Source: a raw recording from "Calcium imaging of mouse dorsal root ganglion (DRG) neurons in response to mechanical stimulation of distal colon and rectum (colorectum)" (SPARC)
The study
The authors image whole DRGs, ex vivo and still connected to the distal colon and rectum, to characterise how colorectal afferents respond to mechanical and chemical stimuli and where their cell bodies lie in thoracolumbar and lumbosacral ganglia.

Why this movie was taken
It is one of many recordings, across mice, ganglia and stimuli, and was not chosen for what it shows. It films the T13 DRG of a male mouse (25.8 weeks, saline group). VGLUT2 sensory neurons express the calcium sensor GCaMP6f (brighter when calcium rises). Only a small share of a ganglion's neurons serve the colon. Judging from the file name, the stimulus is probably graded colorectal distension (15 to 60 mmHg); onset times are not recorded. Widefield; 175 frames, one in 12 of 2100, over about 35 s (timed from this mouse's other recordings), so brief events can be missed. Scale not recorded. Top: fluorescence as deposited, reduced in size. Bottom: same field, aligned, showing each spot's rise over baseline relative to its surroundings (black none, white 4%), lightly smoothed. It hides field-wide changes; focus shifts, movement, debris or dust can also light it up.

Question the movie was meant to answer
Do any neurons in this ganglion change their calcium signal during the recording, and if so where and when?

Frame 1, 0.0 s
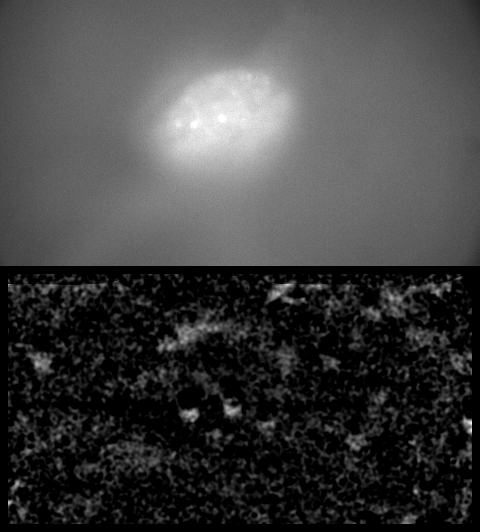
The T13 dorsal root ganglion houses the cell bodies of sensory neurons whose axons split toward the periphery and the spinal cord; a few of them supply the distal colon and rectum. When the gut wall stretches, mechanically gated channels in the colonic endings depolarise the axon, and spikes travel to the ganglion. Each spike that invades a soma opens voltage-gated calcium channels, so GCaMP6f in VGLUT2 neurons should brighten over a fraction of a second and dim more slowly as calcium is pumped out or stored. The probable distension would test which somata receive such spikes.

At this moment the ganglion shows no convincing activity. Its packed neurons glow as a hazy oval, blurred by out-of-focus cells, and three somata in a row stand out. Their brightness may mean high GCaMP6f expression, raised resting calcium or a position near the focal plane; one frame cannot separate these. In the change map, the two strongest spots within the ganglion lie below round dark patches in its lower half, away from these bright cells. Similar dark-and-bright pairs lie outside the ganglion, where there are no somata, so they are probably fixed dust shadows offset because the tissue sits away from its baseline position. A faint band along the ganglion's upper edge probably has the same cause. The neurons therefore appear to be at rest.

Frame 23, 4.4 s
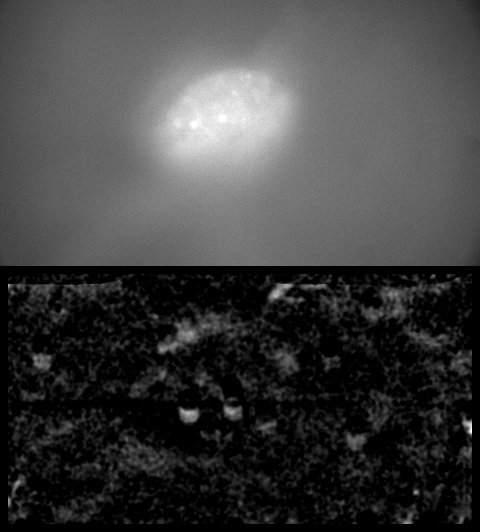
The neurons stay at rest through these 4.4 s: no soma brightens and then fades, as GCaMP6f would during a burst of spikes. The ganglion itself is also still, and the three prominent somata keep their contrast without a calcium rise. The two strong spots in the change map keep their place and roughly their strength throughout, whereas a spike-driven signal should show an onset and decay. Similar dark-and-bright pairs outside the ganglion hold just as steadily, which again favours fixed shadows over cells.

This silence could mean that distension has not begun, that the pressure is below threshold, or that the few colon-supplying neurons lie out of focus. In the same kind of preparation, single spikes at low rates could be resolved in GCaMP6f-expressing DRG somata filmed at 100 frames per second [PMC6513768]. At the sampling kept here, a lone spike could still be missed or be too faint to register.

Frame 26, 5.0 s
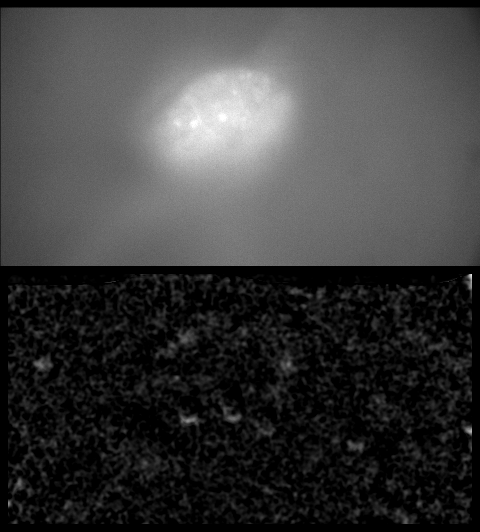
The neurons still show no calcium response, but the ganglion itself moves. A blank strip opens along the upper edge of the fluorescence image between about 4.8 and 5.0 s while the somata stay in place, as expected if the deposited recording had been shifted to follow displaced tissue. The shift is nearly one soma diameter. Because the ganglion is still connected to the colon, this is probably the pull of the first distension step. Spontaneous gut movement fits less well: in a second recording of this ganglion under the same kind of stimulus, probably at another depth, the tissue slides at the same moment, and a comparable published preparation opened its pressure columns by computer-controlled valves [PMC6513768]. The movement therefore probably dates the stimulus, although pressure itself is not recorded.

Over about 0.4 s the two strong spots, the band along the ganglion's upper edge and patches in the cell-free surroundings all weaken together. Calcium clearance would dim individual somata, not empty areas as well. The shared fading therefore supports fixed shadows coming closer to register with their baseline position. The three prominent somata neither flare nor decay separately, so no spike burst is evident, though motion could mask a weak response.

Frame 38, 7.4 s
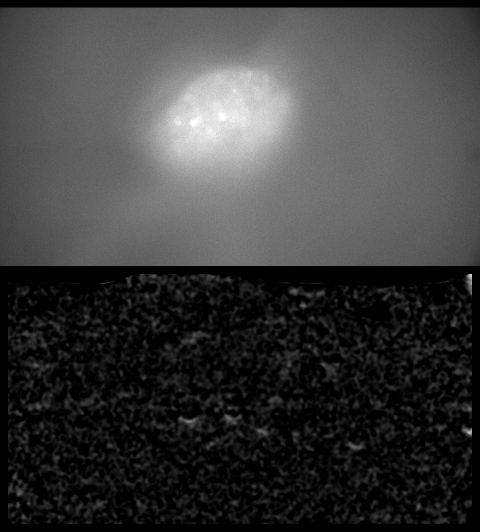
The neurons remain at rest while the ganglion holds its displaced position: over these 2.4 s no soma shows the rise and slower decay that a spike burst would give GCaMP6f. A sudden step followed by a steady hold is what a sustained distension pressure would produce, so the colonic endings are probably being stretched now. The leftmost of the three prominent somata keeps its contrast, and the change map shows no matching rise there.

The two strong spots persist as thin crescents under round dark patches, in the blurred lower part of the ganglion and away from those three somata. A matching crescent lies outside the ganglion, where there are no neurons, which strengthens the fixed-shadow reading. Their persistence means the fading noted at 5.0 s was not a full return to baseline position.

If this is the first and lowest pressure, it has not driven a detectable response here; weak or out-of-focus colon-supplying neurons could still be missed.

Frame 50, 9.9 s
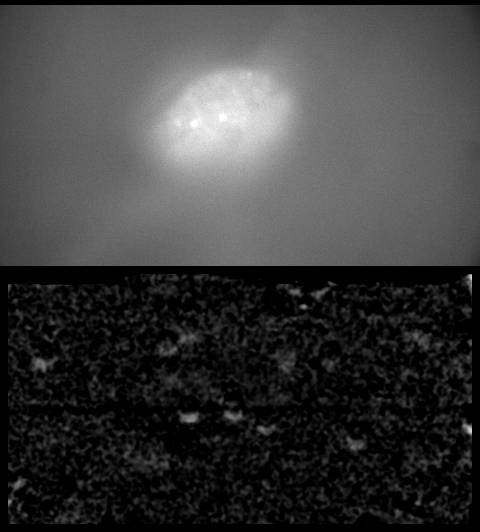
The neurons stay at rest while the ganglion ends its hold and slides partway back. Between about 9.5 and 9.9 s the blank strip that opened at 5.0 s narrows by about a third. The tissue was thus displaced for about 4.8 s, which matches the 5 s pressure steps used in a comparable preparation [PMC6513768]; the movement probably marks the first distension step being released. The incomplete return suggests that the colon or nerve did not relax fully.

The change map brightens in the same step: the two strong crescents thicken, and faint patches appear along the ganglion's upper-left and right margins. However, similar patches strengthen in the cell-free surroundings, which spikes in DRG neurons could not produce. None of the three prominent somata shows a distinct rise of its own. Faint haze near the leftmost soma arrives with the shift, so it is not evidence of calcium entry.

A response to release, as some afferents give, would be partly masked by the movement; a true one should outlast it and then decay within individual somata.

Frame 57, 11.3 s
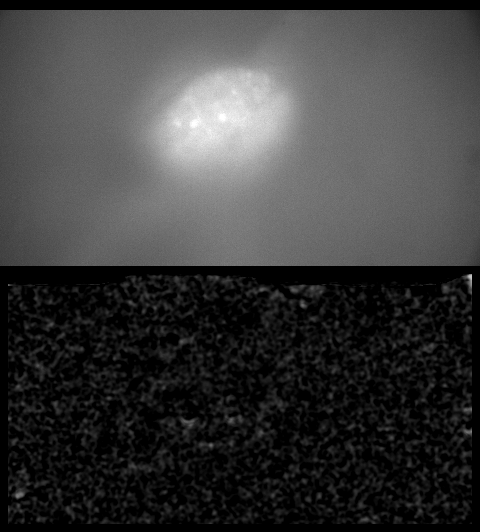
The ganglion slides outward a second time, and the test set at 9.9 s comes out negative: no calcium signal outlasts the movement. After about 1.5 s in the partly returned position, the tissue moves again between about 11.1 and 11.3 s and already passes its first displacement. A new pull, farther than the last and about 6.3 s after it, fits the next step of a rising distension series better than a spontaneous contraction; the second recording of this ganglion slides at the same moment.

The crescents and the patches along the ganglion's margins hold until about 10.9 s, then nearly vanish within 0.4 s as the blank strip widens. Patches in the cell-free surroundings fade with them, so calcium clearance in neurons cannot explain the loss. At 5.0 s the patches also faded as the strip opened, and at 9.5 s they strengthened as it narrowed, so displacement accounts for both directions.

The three prominent somata show no separate rise. With the map now quieter, a real response should be easier to recognise.

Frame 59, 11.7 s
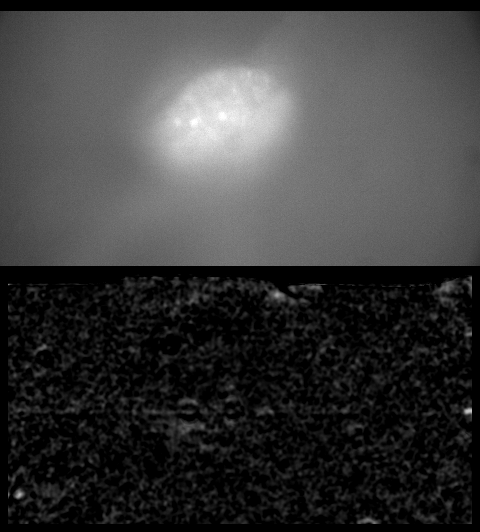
The ganglion keeps sliding the way it moved just before 11.3 s, and its neurons still show no convincing calcium response. The blank strip widens slightly more over these 0.4 s, and new arcs appear above the round dark patches in the lower ganglion, where the crescents had lain below. A similar arc forms over a patch outside the ganglion. The tissue has probably passed its baseline position, reversing the offset of fixed shadows; calcium entry into somata would not do this.

A diffuse glow also grows beneath the left dark patch by 11.5 s and persists to 11.7 s. Out-of-focus neurons there could contribute, but it has no soma-like outline and arrives with the displacement, so it is weak evidence for spikes. The three prominent somata show no matching rise, and the leftmost one and some toward the upper right look softer, suggesting a small focus change. The quiet map at 11.3 s was therefore only a brief passage near baseline.

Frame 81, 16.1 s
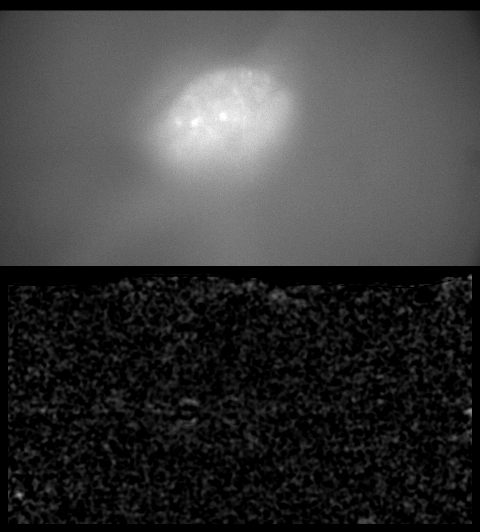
The neurons stay silent while the ganglion holds its second, larger displacement from about 11.3 to 15.9 s, then begins to slide back at 16.1 s. The hold lasts about 4.8 s, like the first, as expected for a timed pressure step. The arcs above the dark patches in the lower ganglion keep nearly the same strength until 15.9 s. The glow beneath the left patch flickers a little but shows no clear rise or steady decline. By 16.1 s the arcs and the glow have almost vanished, as have patches in the cell-free surroundings, while the blank strip narrows slightly; because the map is averaged over neighbouring frames, it can fade just ahead of the movement.

A long train of spikes could hold calcium raised in a soma for seconds, so duration alone does not exclude activity in the glow. Its loss together with cell-free patches, and its lack of a soma outline, make displacement far more likely. The three prominent somata show no matching rise. If this is the second pressure step, it has not recruited a detectable neuron in this focal plane.

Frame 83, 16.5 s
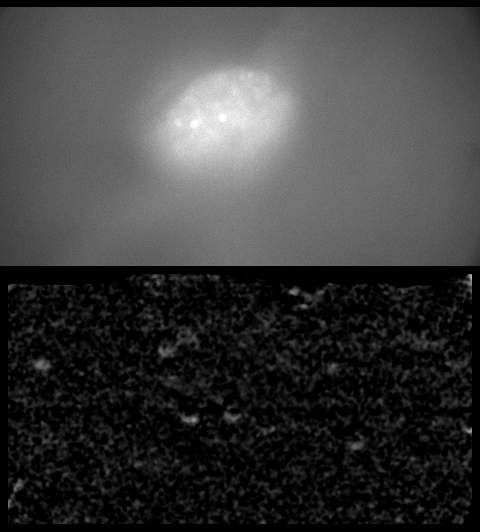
The ganglion completes the return slide that began by 16.1 s, while its neurons still show no convincing calcium response. The blank strip narrows sharply by 16.3 s, and crescents reappear below the two dark patches in the lower ganglion, slightly stronger by 16.5 s. Patches at the upper-left margin and in the cell-free surroundings return with them. The quiet map at 16.1 s was thus another passage near baseline position.

The map shows no spots on the three prominent somata at this release, so there is no sign of an off-response in them. Faint haze near the leftmost returns as it did at 9.5 s, linking it to this tissue position rather than to spikes.

Both outward holds lasted about 5 s, and the two widenings of the strip, like the two narrowings, came about 6.4 s apart. This is the timing of a programmed series of distension steps with short rests; the second recording of the ganglion repeats it at the same moments, which spontaneous contraction would not do.

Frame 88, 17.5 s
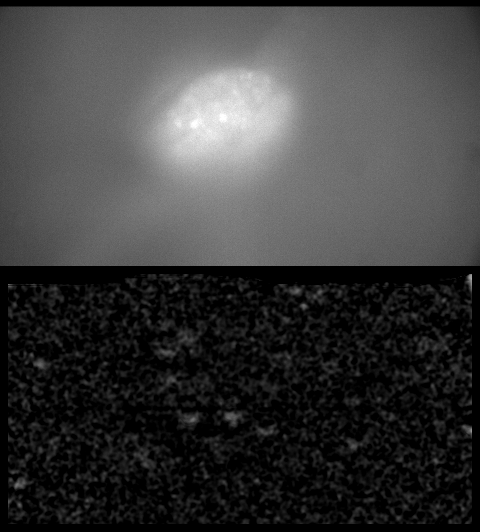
The neurons stay at rest, while the ganglion keeps the position it reached at 16.3 s, probably in the rest between two distension steps. Until 17.3 s the two crescents in the lower ganglion persist, and a third grows near its blurred lower-right margin from about 16.9 s. Out-of-focus neurons could lie there, but this crescent follows the lower rim of a dark patch like the other two, so a fixed shadow explains it better than calcium entry.

Between 17.3 and 17.5 s all three crescents and the cell-free patches dim together, too widely shared to be calcium clearance in neurons. The blank strip does not change, and in the fluorescence itself the shadows keep their contrast, so the tissue has not yet moved. The change map is averaged over neighbouring frames, which can make it fade just before a shift. None of the three prominent somata shows its own rise and decay. A neuron that went on firing after release should have stayed bright in this still interval, and none does.

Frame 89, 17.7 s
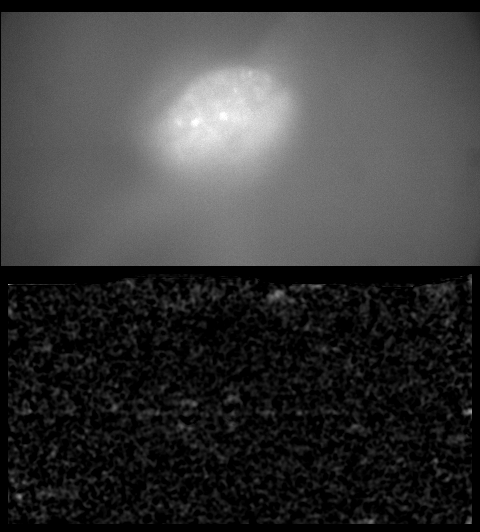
The ganglion slides outward a third time within a single 0.2 s step, and its neurons still show no calcium response. The blank strip doubles in width, and the crescents below the two dark patches in the lower ganglion give way to faint arcs above them, the same reversal seen by 11.7 s. The haze at the upper-left margin and the crescent near the lower-right margin disappear in the same step. GCaMP6f clearance would dim a soma in place rather than move its signal to the other side of a patch.

None of the three prominent somata brightens in the map. The brightest new patch lies above the ganglion, away from visible somata.

This third widening follows those near 5 and 11 s by a similar interval and carries the tissue farther than either. A pull that grows with each repeat is what rising distension pressure should give, so this is probably the third step; a perfusion pump would have no reason to pull harder each time.

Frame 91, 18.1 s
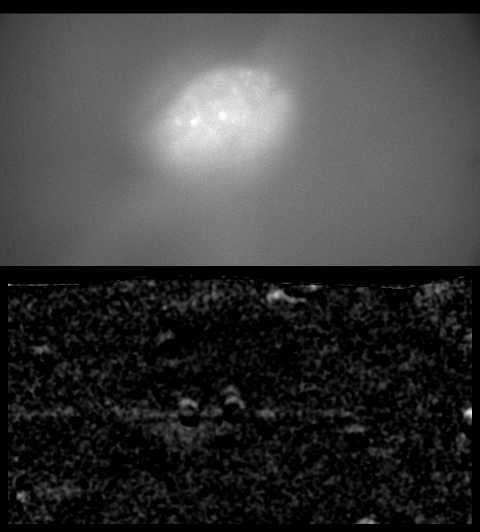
The ganglion completes the slide that began at 17.7 s, and its neurons still give no convincing calcium response. The blank strip widens slightly more, and the faint arcs above the two dark patches in the lower ganglion strengthen, almost entirely by 17.9 s, then hold to 18.1 s. This quick step followed by a hold suggests the tissue has moved past its baseline position and paused, as it did after 11.7 s.

The diffuse glow beneath the left patch returns with the arcs. Its appearance at the same displacement in two successive cycles favours a position effect, although stretch-driven firing of out-of-focus neurons could also recur with a pull. It still has no soma outline, and a faint level band beside it extends into cell-free surroundings, so shadows or sensor pattern fit better. A new patch near the upper-left margin likewise pairs with a dark area. None of the three prominent somata shows a matching rise.

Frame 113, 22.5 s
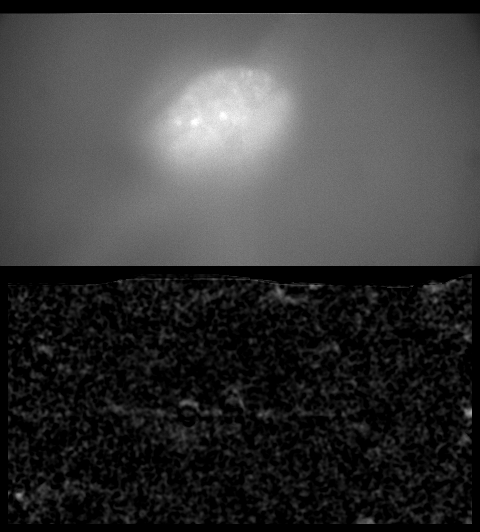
The neurons stay silent through a third hold, with the ganglion at its displaced position from about 17.7 to 22.5 s. From 18.1 to 21.7 s the arcs above the two dark patches in the lower ganglion persist, and the glow beneath the left one stays nearly level, with no clear onset or decay. By 22.5 s the arcs, the glow, the level band and the cell-free patches above and beside the ganglion have all weakened together, which calcium clearance in DRG neurons cannot explain. The blank strip is still at its held width, so this fading belongs to the map's averaging over neighbouring frames rather than to movement already made. A small arc that appears by 21.1 s also lies outside the ganglion, so it is not a responding soma.

None of the three prominent somata shows a rise of its own. In a comparable preparation of lumbosacral ganglia, distension at 30 mmHg and above also recruited high-threshold colorectal afferents [PMC6513768]. If this is the third pressure step, no such neuron is detectable in this focal plane.

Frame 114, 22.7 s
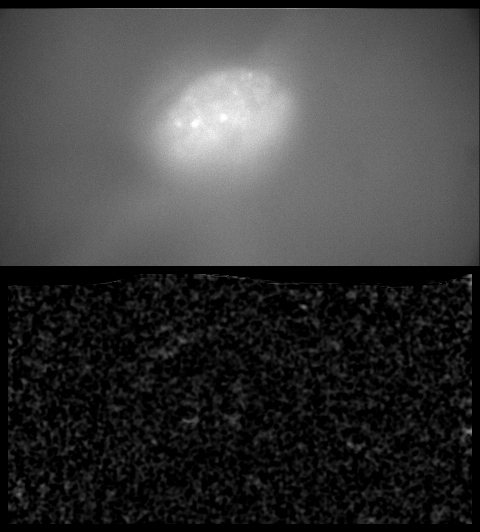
The ganglion makes most of its third return slide in this 0.2 s step, and its neurons still show no convincing calcium response. The blank strip narrows by more than a third, and the arc above the left dark patch in the lower ganglion gives way to a faint crescent below it, as it did by 16.3 s. The crescents are still weak in the time-averaged map, although the tissue has already come back.

The diffuse glow and the level band vanish in the same step. GCaMP6f in a soma usually takes several tenths of a second or longer to dim after a burst, so this loss is too abrupt for calcium clearance and strengthens the displacement reading. Haze returns along the ganglion's upper-left margin, as in the earlier returns.

The map shows no spots on the three prominent somata, so none responds to the release. Return slides near 9.5, 16.1 and 22.7 s each end a hold of about 5 s, which supports timed distension steps rather than gut contractions.

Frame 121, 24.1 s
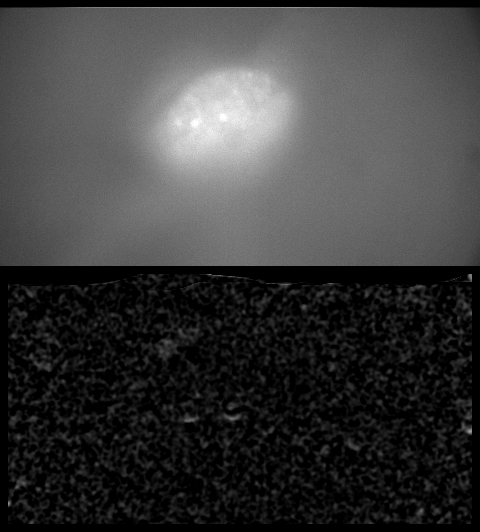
The ganglion completes its third return slide by 22.9 s and then keeps its place, probably in the rest before another distension step; its neurons still show no convincing calcium response. The crescents below the two dark patches in the lower ganglion strengthen in the first 0.2 s, together with cell-free patches on both sides, and stay until 23.9 s. All dim together by 24.1 s, too widely and abruptly for calcium clearance. The blank strip has not changed, so this dimming again comes from averaging between frames in the map.

The haze at the upper-left margin behaves slightly differently: by 23.7 s its lower part gathers into a rounder spot while the crescents hold steady. An out-of-focus neuron could do this, but the spot lies over one of two round shadows fixed in that part of the field and fades with the cell-free patches, so a shadow is likelier. The three prominent somata show no matching rise.

This shared dimming follows the one at 17.5 s by about 6.6 s. If the step series continues, another outward slide should come almost immediately.

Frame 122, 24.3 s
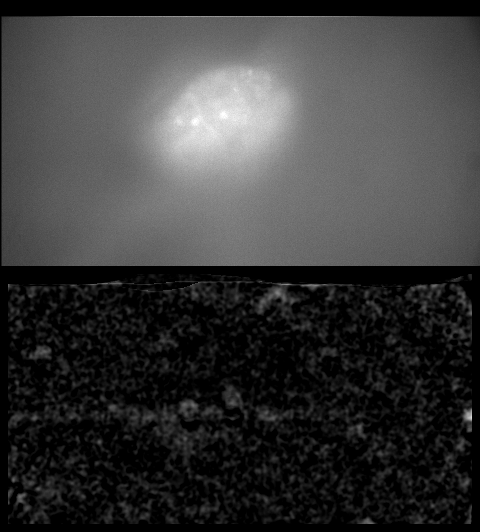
The ganglion makes its fourth outward slide, right when the rhythm predicted, and its neurons still show no convincing calcium response. Within 0.2 s the blank strip more than doubles to its greatest width so far, and the crescents below the two dark patches in the lower ganglion largely give way to brightness above them, while the glow, the level band and the patch above the ganglion return.

The brightness above each dark patch is now rounder, closer to a soma in outline, and GCaMP6f can rise this fast, so onset speed alone cannot exclude firing. However, each spot sits where the earlier arcs formed and is again paired with a dark rim, and the band runs into cell-free surroundings, so displacement remains likelier. The three prominent somata show no matching rise.

Outward slides near 5.0, 11.3, 17.7 and 24.3 s give a steady period of about 6.4 s, and each has carried the tissue farther than the last. Four growing pulls match a published series of 15, 30, 45 and 60 mmHg [PMC6513768], so this is probably the fourth step.

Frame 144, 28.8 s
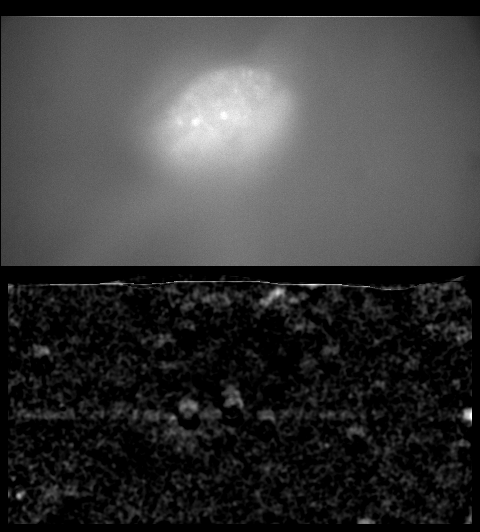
The neurons stay silent through a fourth hold, with the ganglion resting at its largest displacement for about 4.5 s. The caps of brightness above the two dark patches in the lower ganglion finish strengthening by 25.1 s, then persist to 28.8 s with only small flickers. In other preparations, many stretch-sensitive colonic afferents keep firing through a sustained stretch, so a plateau alone could be a calcium signal. Here, though, a similar cap sits over a dark patch in the cell-free area to the right of the ganglion and follows the same time course. The rounder outline noted at 24.3 s is therefore poor evidence for a soma.

The glow beneath the left patch also stays nearly level, without a clear onset or decay. None of the three prominent somata shows its own rise. If this is the highest pressure of the series, it should recruit both low- and high-threshold afferents, so the silence says that few or none of them give a detectable signal in this focal plane.

If the rhythm continues, the return slide should come near 29.3 s.

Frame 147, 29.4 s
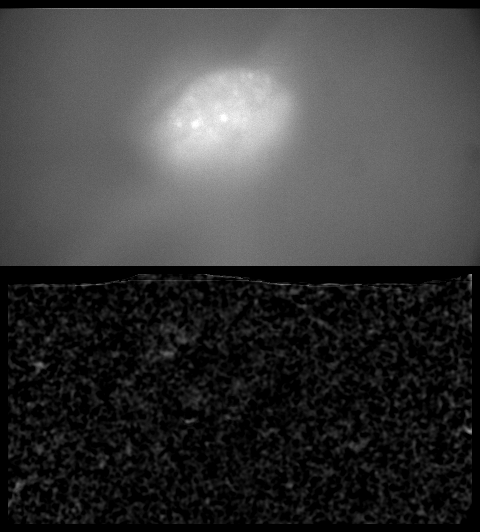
The ganglion makes its fourth return slide on schedule, and its neurons still show no convincing calcium response. The caps above the two dark patches in the lower ganglion hold until 29.0 s, fade in place by 29.2 s, and are gone by 29.4 s, when the blank strip has narrowed by about half. Fading in place could resemble calcium clearance, but the patch above the ganglion, the level band and the cell-free spots dim in the same steps, and the map's averaging over neighbouring frames accounts for a fade just ahead of the movement. A thin crescent then appears below the left dark patch and faint haze returns at the upper-left margin. None of the three prominent somata brightens in the map.

Return slides near 9.5, 16.1, 22.7 and 29.4 s are almost equally spaced, and the fourth hold again lasted about 5 s. This is probably the release of the fourth distension step. Spontaneous colonic contractions need not keep such equal holds and gaps.

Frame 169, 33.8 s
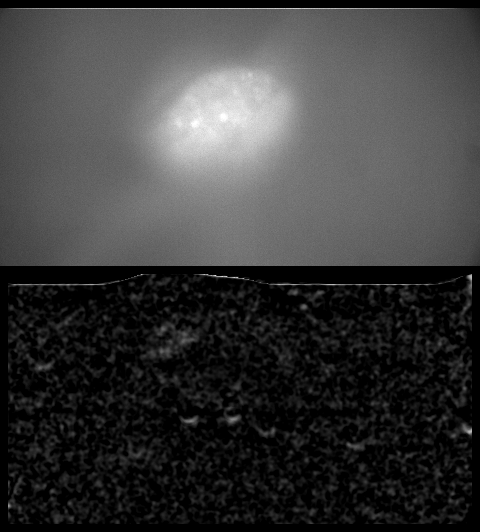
The ganglion finishes its fourth return slide by about 29.6 s and then stays put, while its neurons still show no convincing calcium response. The crescents below the two dark patches in the lower ganglion and those in the cell-free surroundings persist to 33.8 s. The outward slide expected near 30.7 s does not appear, although earlier displaced holds lasted about 5 s and should have been caught. A series that stops after four growing pulls fits a programme of four distension pressures that has now ended, better than a pump or spontaneous contractions. The tissue stays displaced by about half its largest excursion, so it has not fully returned to its starting position.

Haze along the upper-left margin lasts throughout, but it arrived with the slide, lies over round shadows fixed in the field and has no soma outline. None of the three prominent somata shows its own rise. No after-discharge is visible in this still interval; weak or out-of-focus responses remain possible.

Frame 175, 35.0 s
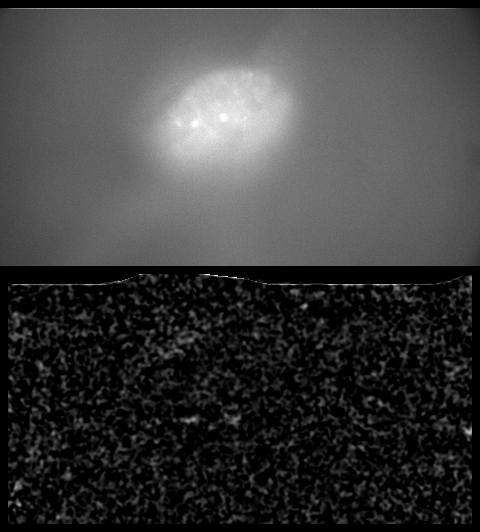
The neurons stay at rest to the end of the recording, and the ganglion keeps nearly the position it reached at about 29.6 s. The blank strip is unchanged and the two crescents in the lower ganglion persist, while the one near the lower-right margin fades by about 34.2 s and a cell-free spot to the left becomes rounder. Small opposite changes inside and outside the ganglion fit a slight sideways drift, not calcium entry. Haze at the upper-left margin gathers a little but stays diffuse. In the last frame fine grain rises everywhere, including cell-free areas, probably because less averaging is possible there, so the apparent weakening of the haze is not calcium clearance.

Over these 35 s, then, no soma shows a convincing calcium response; the clear events are four displacements of the tissue that probably mark four distension steps. That does not show that this ganglion ignores the colon: the few colon-supplying neurons may lie out of focus or fire too weakly or briefly to register here.

